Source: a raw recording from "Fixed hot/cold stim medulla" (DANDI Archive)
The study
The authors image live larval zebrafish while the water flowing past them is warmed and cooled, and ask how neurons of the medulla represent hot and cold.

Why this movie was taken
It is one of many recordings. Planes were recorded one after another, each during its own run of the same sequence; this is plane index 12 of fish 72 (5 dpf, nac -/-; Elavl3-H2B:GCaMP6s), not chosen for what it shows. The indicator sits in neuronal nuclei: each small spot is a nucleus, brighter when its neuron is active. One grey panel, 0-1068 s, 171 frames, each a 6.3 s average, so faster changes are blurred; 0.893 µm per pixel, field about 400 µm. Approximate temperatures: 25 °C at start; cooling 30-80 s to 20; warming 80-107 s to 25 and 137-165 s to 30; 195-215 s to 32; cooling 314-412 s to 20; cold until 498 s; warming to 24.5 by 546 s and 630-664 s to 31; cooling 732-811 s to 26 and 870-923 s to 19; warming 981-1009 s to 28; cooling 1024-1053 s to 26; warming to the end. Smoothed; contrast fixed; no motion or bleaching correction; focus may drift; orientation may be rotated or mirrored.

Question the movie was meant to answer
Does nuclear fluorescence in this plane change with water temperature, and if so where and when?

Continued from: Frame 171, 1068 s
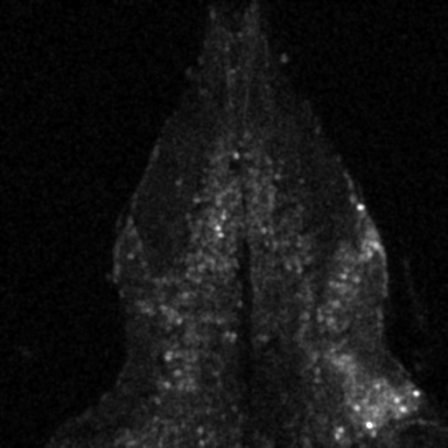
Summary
Hindbrain neurons report recent firing here through nuclear calcium, smoothed by slow clearance and averaging. Cooling recruited them in stages. A small medial set, including a mirror-image pair, rose early (25-31, 327 and 760 s) and shut off near 20-23 °C. A larger population beside the cleft, in and beyond the lateral group, along the margins and toward the broad end joined later, near 57-75, 377-420 and 886-924 s; about 180 of 300 nuclei followed rose in both later deep coolings. Half of the population's rise was lost within about 30 s of its peak while the water stayed cold (421-496 and 930-967 s), at nearly constant tissue depth, so adaptation or loss of a drive tied to falling temperature is likelier than a simple cold readout.

A few lateral neurons and one nearer the midline brightened during warmings (540, 653, 993-1005 s), but some also fired during holds. One lateral nucleus was bright in both hot phases (194, 226-251, 691-760 s). Most medial neurons stayed quiet in warmth, except for a brief burst at 214-220 s. Brain movement through the plane accompanied the warmings.

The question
Yes for cooling. Nuclear fluorescence in many medial, lateral, margin and broad-end nuclei rises during deep cooling, in all three cycles (75, 408-420, 924 s), and a few medial nuclei rise during milder cooling from warm water (327, 760 s). A similar rise and partial decline in the cold occurs in three other planes of this fish and in two other fish. The decline, with most responding nuclei losing over half their rise by 464-490 s, suggests that change or recent history matters more than absolute cold. Other larvae cooled to 11 °C showed a hindbrain calcium surge that persisted until rewarming (PMC8996001); a direct effect of cold may contribute here but does not predict the early decline. Warming and heat excitation are only candidates, in a few cells, and sustained heat coding is unsupported. Plane shifts (88-125, 515-546, 980-1005 s) hide or inflate responses around warmings, and swimming, which was not recorded in this movie, could drive some of them.

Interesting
1. The mirror-image medial set lights up after a drop of 1-2 °C in warm water, stays bright through a minute of almost steady water (811-870 s), then shuts off as the larger population grows (905-924 s). It also fired at 603-628 s in steady water near 25 °C. These cells may signal mild coolness relative to recent warmth and be inhibited in deeper cold, but cooling is not their only trigger. I am moderately confident. Small temperature steps from several baselines, with tail tracking and silencing of later recruits, would test this.

2. Of the two cells beyond the lateral group, the one nearer the broad end joins last and dims first in all three coolings (82-94, 427-452, 936-952 s), twice before warming. They may differ in threshold, adaptation or calcium clearance, or one may simply respond more strongly, since its peak exceeds the display range. Confidence in the order is fairly high, in the reason low. Repeated cold holds imaged faster and without clipping could separate these.

3. The tissue slides a few micrometres along its axis with the rate of temperature change, and the depth in view shifts on warming and returns later; axial sliding of this kind also appears in all five other recordings compared. Temperature therefore probably moves the preparation, as reported in other cooled larvae (PMC8996001), and apparent thermal tuning can be partly mechanical, especially during warming. I am confident of the movement and fairly confident of its cause. A calcium-insensitive nuclear marker imaged alongside would correct for it.

